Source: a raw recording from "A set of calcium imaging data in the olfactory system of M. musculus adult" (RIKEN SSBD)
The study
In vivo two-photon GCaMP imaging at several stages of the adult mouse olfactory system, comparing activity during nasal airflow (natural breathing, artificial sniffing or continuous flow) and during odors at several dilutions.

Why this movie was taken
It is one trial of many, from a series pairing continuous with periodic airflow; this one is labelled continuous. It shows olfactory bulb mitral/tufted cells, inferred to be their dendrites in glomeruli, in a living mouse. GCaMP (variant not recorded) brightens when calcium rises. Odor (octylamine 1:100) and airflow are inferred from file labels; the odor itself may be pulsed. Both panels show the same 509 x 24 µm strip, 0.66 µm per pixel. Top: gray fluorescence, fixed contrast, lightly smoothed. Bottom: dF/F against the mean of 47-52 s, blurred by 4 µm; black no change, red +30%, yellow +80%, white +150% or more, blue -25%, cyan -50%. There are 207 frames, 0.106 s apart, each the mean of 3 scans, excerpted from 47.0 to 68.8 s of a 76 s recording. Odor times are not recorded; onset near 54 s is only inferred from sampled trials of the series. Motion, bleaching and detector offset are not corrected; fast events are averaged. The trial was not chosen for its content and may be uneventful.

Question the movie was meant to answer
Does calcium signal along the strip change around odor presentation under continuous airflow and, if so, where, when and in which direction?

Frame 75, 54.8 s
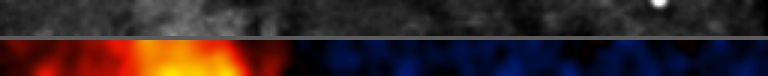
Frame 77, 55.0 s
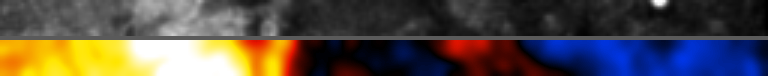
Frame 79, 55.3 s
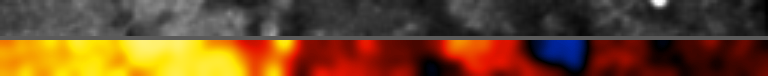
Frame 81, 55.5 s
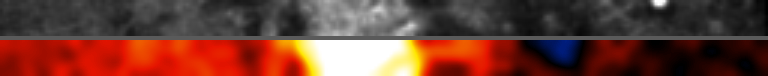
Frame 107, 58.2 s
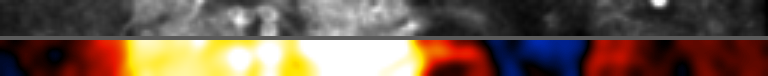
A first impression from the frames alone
A territory first dips, then gains a larger lagging response with each pulse. Seen: these dendrites fall about 15-20% below baseline at 55.0 s, then swing weakly around baseline (below at 55.7, 56.3 and 58.1 s, above at 58.2 s). They then peak progressively higher, visibly so at 58.7, 59.4, 60.0 and 60.7 s, up to about 43%. The first glomerulus is nearly steady meanwhile and mid-strip is falling. Inference: the growth could be facilitation, slow odor accumulation reaching a weakly sensitive receptor, or release from inhibition as mid-strip weakens. Its inverse trend to mid-strip makes the last idea attractive. Adaptation alone cannot produce growth.

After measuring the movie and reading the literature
One bulb territory responds late to repeated odor
In both recordings with steady airflow, one patch of a mouse's olfactory bulb first dimmed, gave small flashes to the first five or six odor pulses, and then flashed more strongly while another patch about 0.2 mm away faded; why is untested.

The right end of the strip, dendrites around a bright body, behaves much as the first reader described. As the left glomerulus starts to respond, this territory falls to 17% below baseline at 55.0 s; the lowest resting value is -5%. It then pulses about every 0.6 s, lagging the left glomerulus by about a quarter cycle. Six pulses peak at +11 to +16%, the next four at +28, 31, 35 and 47%.

It does not grow with each pulse. Fitted amplitude is flat for six pulses, then rises about 1.6-fold, far above the baseline fit and outside what frame sampling would give. A step describes this trial better than a ramp; in the second continuous trial a ramp is slightly better, so I claim only late growth. Some of the peak growth is a rising floor, perhaps partly general, since signal stays raised in most columns after the odor.

Late amplitude growth appears in 2 of 2 continuous-airflow trials and, over all ten pulses, 0 of 2 periodic trials, where the first response is already large. The dip exceeds baseline only in the continuous trials. All four movies show one strip and one odor, with no odor-free control. Averaging three scans, blur, display and motion do not account for the growth.

The cause is untested. The reader preferred disinhibition as mid-strip weakens. In its favor, the slow rise of this territory follows mid-strip decline beyond a linear trend in all four trials, and so does pulse amplitude in the main one. Against it, amplitude shows no such relation in the other three; it rises while mid-strip is still at 62-69% of peak, and then stays nearly flat for several pulses as mid-strip falls to about a third or less. Stronger mid-strip between trials does not predict a weaker response here. Fading of inhibition from another source is equally open, so adaptation cannot be dismissed as the reader did.

I lean, at about 0.45, towards excitatory drive building over pulses in a weakly sensitive glomerulus. This rests on the nearest paper that I opened, PMC8059884: glutamate onto mitral/tufted dendrites can facilitate, adapt or be suppressed in different glomeruli, calcium follows it, and weakly responsive glomeruli are slowly recruited at higher concentration while a sensitive one adapts. The large first response under periodic airflow counts against simple accumulation.

The likely source paper was not readable. I rate this a real, modestly replicated new example of a known kind.

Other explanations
1. DISINHIBITION as mid-strip weakens (reader's favourite), about 0.22. For: amplitude against mid-strip mean -0.96 (Oca_21), -0.87 (Oca_22), -0.79, -0.47 (periodic), pulses 2-10; after removing linear trends amplitude still gives -0.71 in Oca_21, and R's cycle mean gives -0.79, -0.56, -0.56, -0.25, negative in 4 of 4. The increase comes one pulse earlier in Oca_22, where mid-strip half-decays 0.24 s earlier. The first periodic pulse is large before mid-strip has risen. Against: detrended amplitude correlation vanishes in 3 of 4 trials (+0.16, +0.01, -0.08); when R increases, mid-strip is still at 62-69% of peak, and R amplitude is then nearly flat for three pulses (0.77-0.80; 0.73-0.75) while mid-strip drops to 33% and 27%. Between trials, stronger mid-strip does not go reliably with weaker R (-0.27, -0.38, n=10 pulses each). Nine smooth points per trial make any such correlation weak evidence.
2. FADING of early inhibition or receptor antagonism from another source, about 0.23. For: the dip; the dark zone beside R is mostly 10-30% down during odor and lifts late. So adaptation could produce growth if inhibition is what adapts. Against: no direct evidence.
3. ARTEFACT, about 0.05. Against: checks, agreement of both panels and trials. For: R stays about +0.5 gray dF/F after odor, and most other columns are raised too, so the floor rise may be partly general.
4. CHANGING odor delivery, about 0.05. Against: the left glomerulus does not grow.

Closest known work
PMC8059884 (eNeuro 2021, opened, passages read). Same: M/T dendrites in glomeruli, artificial inhalation, facilitating, adapting, suppressive and biphasic (3.5% of pairs) patterns, with facilitation in weak glomeruli beside an adapting sensitive one. It also reports that suppressive M/T calcium nearly always came with glutamate suppression, which counts against purely postsynaptic inhibition. Differs: glutamate and red calcium sensors, inhalation-driven rather than odor under continuous airflow. Left as new: at most this example, in one territory, of a delayed increase under continuous airflow.
PMC6367436 (abstract only): lateral inhibition comes from a handful of surrounding glomeruli, so mid-strip inhibition is possible but not the default.
PMC3610170, PMC4672005 (abstracts only): M/T temporal dynamics and adaptation.
PMC7424866 (tried as a paper on repeated sampling): could not be opened.

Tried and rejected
Motion/focus, display scaling, and frame-sampling alias (simulation): none explains the growth. A general step at pulse 6-7: supported against a ramp in Oca_21 only; withdrawn as a general claim. Proportional disinhibition: mixed, neither shown nor excluded. Dip as a general feature: not separable from sniff modulation in periodic trials. Uniform drift: rejected for amplitude, not for the floor. A check's windows double-count some periodic-trial peaks; checks replace them.

